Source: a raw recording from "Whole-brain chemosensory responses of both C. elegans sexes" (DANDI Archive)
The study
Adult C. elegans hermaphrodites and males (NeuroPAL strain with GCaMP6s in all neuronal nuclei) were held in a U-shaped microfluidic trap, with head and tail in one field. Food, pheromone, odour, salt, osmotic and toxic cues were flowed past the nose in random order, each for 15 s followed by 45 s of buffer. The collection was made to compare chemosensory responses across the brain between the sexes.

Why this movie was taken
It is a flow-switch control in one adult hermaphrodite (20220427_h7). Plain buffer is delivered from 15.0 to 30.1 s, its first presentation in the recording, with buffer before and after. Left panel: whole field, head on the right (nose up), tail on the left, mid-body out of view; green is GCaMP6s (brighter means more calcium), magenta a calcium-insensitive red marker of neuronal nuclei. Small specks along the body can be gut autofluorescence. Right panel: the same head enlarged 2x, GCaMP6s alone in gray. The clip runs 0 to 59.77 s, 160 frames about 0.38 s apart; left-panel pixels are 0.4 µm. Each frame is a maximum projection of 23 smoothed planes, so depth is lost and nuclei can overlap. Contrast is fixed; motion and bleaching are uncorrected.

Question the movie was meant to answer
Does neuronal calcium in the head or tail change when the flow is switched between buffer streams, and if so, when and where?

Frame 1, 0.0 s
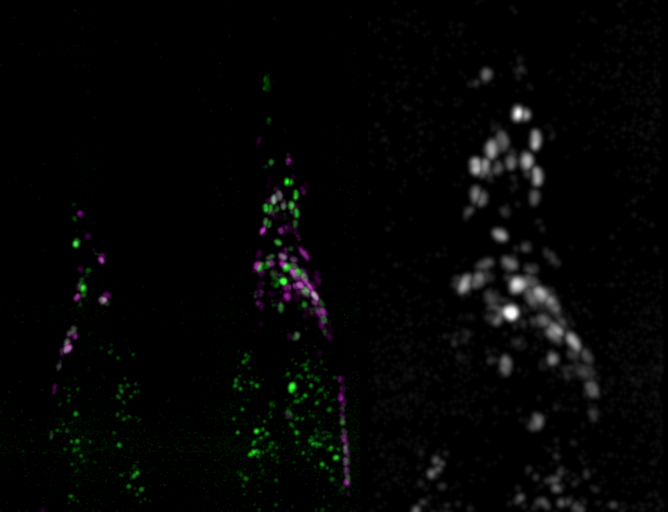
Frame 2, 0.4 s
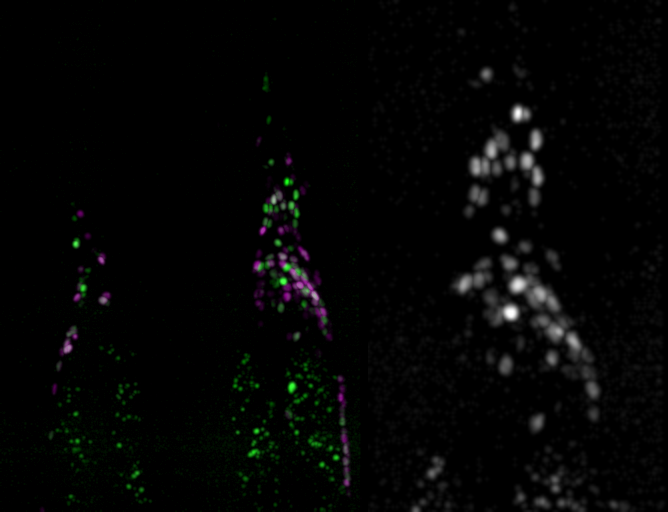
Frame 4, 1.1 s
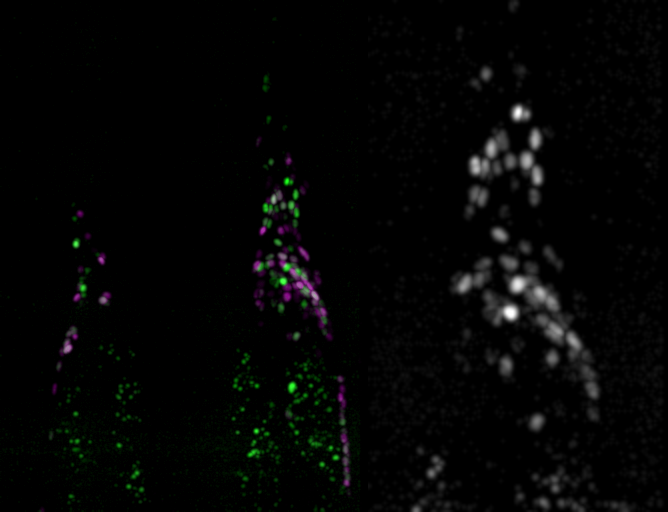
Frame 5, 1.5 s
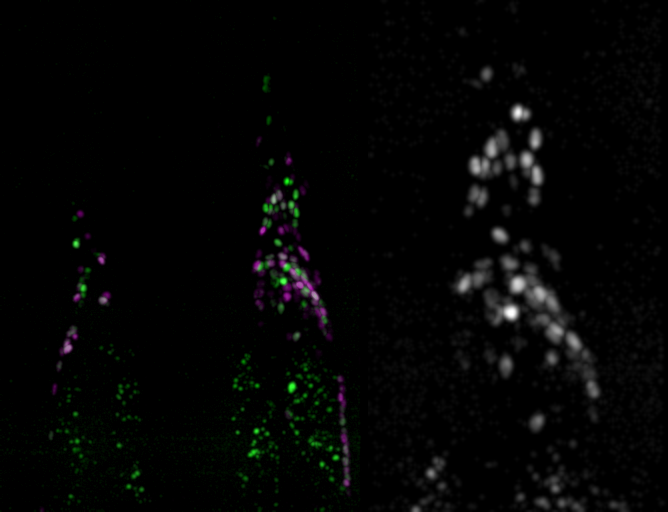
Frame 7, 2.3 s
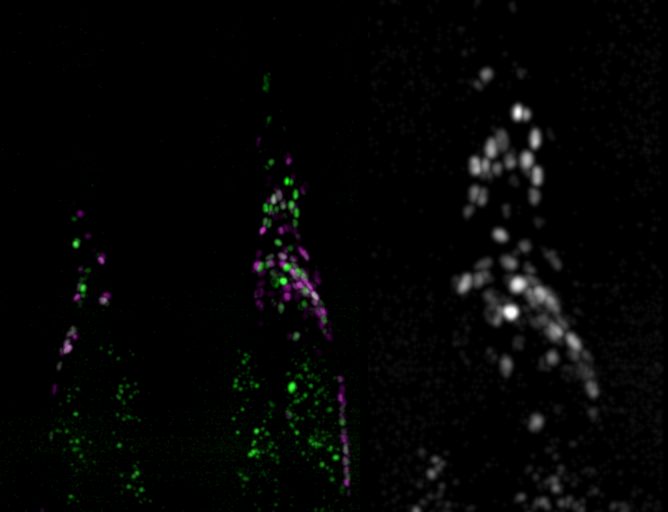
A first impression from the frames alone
The 'calcium-insensitive' red marker follows the calcium time courses, often with larger changes. Seen: nuclei in the posterior head group turn from mainly one marker to strong in both as the transition proceeds, and the red marker rises and falls with GCaMP6s in the same nuclei. The notes give a median correlation of 0.94 in 31 changing nuclei. Simple GCaMP bleed-through should give a smaller fractional change in red, so larger red changes point instead to exchanged labels, a different channel assignment or background subtraction. Ratiometric correction would cancel or invert real signals.

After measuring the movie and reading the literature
Calcium and reference colours appear swapped in clips
In these worm clips the colour labelled as the unchanging marker carries roughly 14 times more of the activity-dependent light than the colour labelled as the calcium sensor, so the two labels were very probably exchanged, although the filter records that would prove it are missing.

What could not be tested comes first: the raw channel order, lasers and filters are not given, and no single-label worm was available. The asymmetry below is measured; its cause is inferred.

NeuroPAL worms carry GCaMP6s, which brightens with calcium, and red proteins, which should not. The first reader saw the supposedly constant marker follow GCaMP, often with larger changes. That is confirmed. In the main movie 32 of 194 ROIs were active, with median correlation 0.94 between channels. Over six movies, red changed by the larger fraction in 66 of 74 unclipped active ROIs with clear green. Green is drawn independently of red, and clipping hides red changes.

Fractions depend on background, so I measured slopes. In five movies each unit gained in 'green' goes with 11.5 to 14.5 in 'red' among 60 well-correlated ROIs; without that filter about 14 to 17. Noise gain is similar in both channels. Shared movement would give the static ratio, but green gains less than that in 67 of 74 ROIs. Of 191 active ROIs, 23 changed only in red and none only in green. A synthetic set made as labelled gave 0 and 174.

I infer that 'magenta' is mainly GCaMP6s and 'green' mainly a static reference receiving about 6-7% of GCaMP light (probability 0.90). The metadata leave indicator and excitation blank. Whether the archive order or the clip making is at fault is unknown.

Several results pull the other way. Gut granules are about twice as bright in 'green', which an exchange explains only if red-channel autofluorescence is strong. In two movies 22-39% of green-changing head pixels show no red change; most are decreases, perhaps bleaching or slight shifts. Green and red difference images match only moderately (0.23-0.80), and 8 of 74 unclipped ROIs change more in green. Maximum projection can superpose nuclei and may produce some red-only ROIs, but should not favour one channel. The NaCl movie has a single usable ROI.

Practical consequence for these clips: the gray head panel shows mostly reference, and green/red as labelled falls as green rises in 64 of 74 ROIs, so ratio correction would often invert the signal. Read in red, 14 of 32 active ROIs in the main movie change fastest before the 15.0 s switch, 12 of them at 9-12 s, so much of the change started without the switch.

The source paper was not reached. The nearest paper opened (PMC9518861) assumes that a calcium-independent channel holds only noise and motion. This is a labelling artefact, not biology.

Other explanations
1. Labels correct, GCaMP bleeding into red: needs bleed above 1000% and predicts green-only ROIs (174 simulated, 0 seen). Remaining support: bright gut granules in green. 0.03.
2. Unusual excitation or filters, e.g. both channels at 488 nm: not excluded without metadata, but the 'red' detector would still have to catch most GCaMP light. 0.05.
3. Shared movement or focus: predicts dG/dR equal to static G/R; it is lower in 67 of 74 ROIs. Contributes at most small parts; the OP50 movie shifts up to 2.5 px. <0.01 as main cause.
4. Display, clipping, smoothing: excluded as main cause by independent green drawing and unclipped ROIs. <0.01.
5. Maximum projection superposing different nuclei: can mix a red nucleus with a green neighbour, spread the slopes and produce some red-only ROIs. It does not favour one channel, so 23 against 0 and a common slope are hard to obtain. Depth is lost, so not tested directly. <0.01.
6. Background subtraction: affects fractional size, not slopes. <0.01 as sole cause.
7. A truly activity-dependent red protein: 0.01.

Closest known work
Nearest opened: PMC9518861 (TMAC; passages), which states that fluctuations of a calcium-independent channel must be noise or motion. Same: the two-channel logic. Different: no exchanged channels in the passages read. PMC8367385 (fDNC; passages): nuclear red protein in all its strains, segmentation on tagRFP never on GCaMP, NeuroPAL filter table; same kind of labels, other set-up, no such covariation in passages read. PMC11228852 (TWISP; passages): NeuroPAL plus GCaMP6s, segmented on tagRFP-T; its crosstalk is optogenetic. PMC13661047 (opening only): head activity with bacterial or control buffer stimuli. What is left as new is only a data-labelling note for these clips, no biology.

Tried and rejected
Against or limiting my reading: (a) Gut granules as spectral standard point to the stated labels. (b) Green-changing pixels without red change: 21-69% of whole-field pixels over six movies by a fixed threshold, reaching 50-69% in some comparisons of the main, copper and NaCl movies. By region, in two movies: 94-98% and 75-90% in gut, 22-39% in head; only about a quarter of the head exceptions are increases (26-28%), compatible with bleaching or small shifts of a static label, not proven. For head changes above 0.5 units the exceptions are 17% and 26% (main), 10% and 26% (copper). (c) Frame-to-frame correlation is low, 0.03-0.46; only slow changes are tested. (d) Different nuclei also correlate strongly in absolute value, 0.47-0.70, so correlation alone is weak. (e) The slope depends on selection: quartiles 14.4-32.9, up to 106, for all main-movie ROIs with correlation >0.8; dG/dR rises from 0.047 to 0.069 as the green threshold rises from 0.2 to 1.0, probably through the display floor. (f) G/R ratio falls as green rises in only 64 of 74 ROIs; correlation with red is partly built in because red is the denominator. (g) Reading red with a ceiling of 255 wrongly showed no saturation, corrected before tracing.

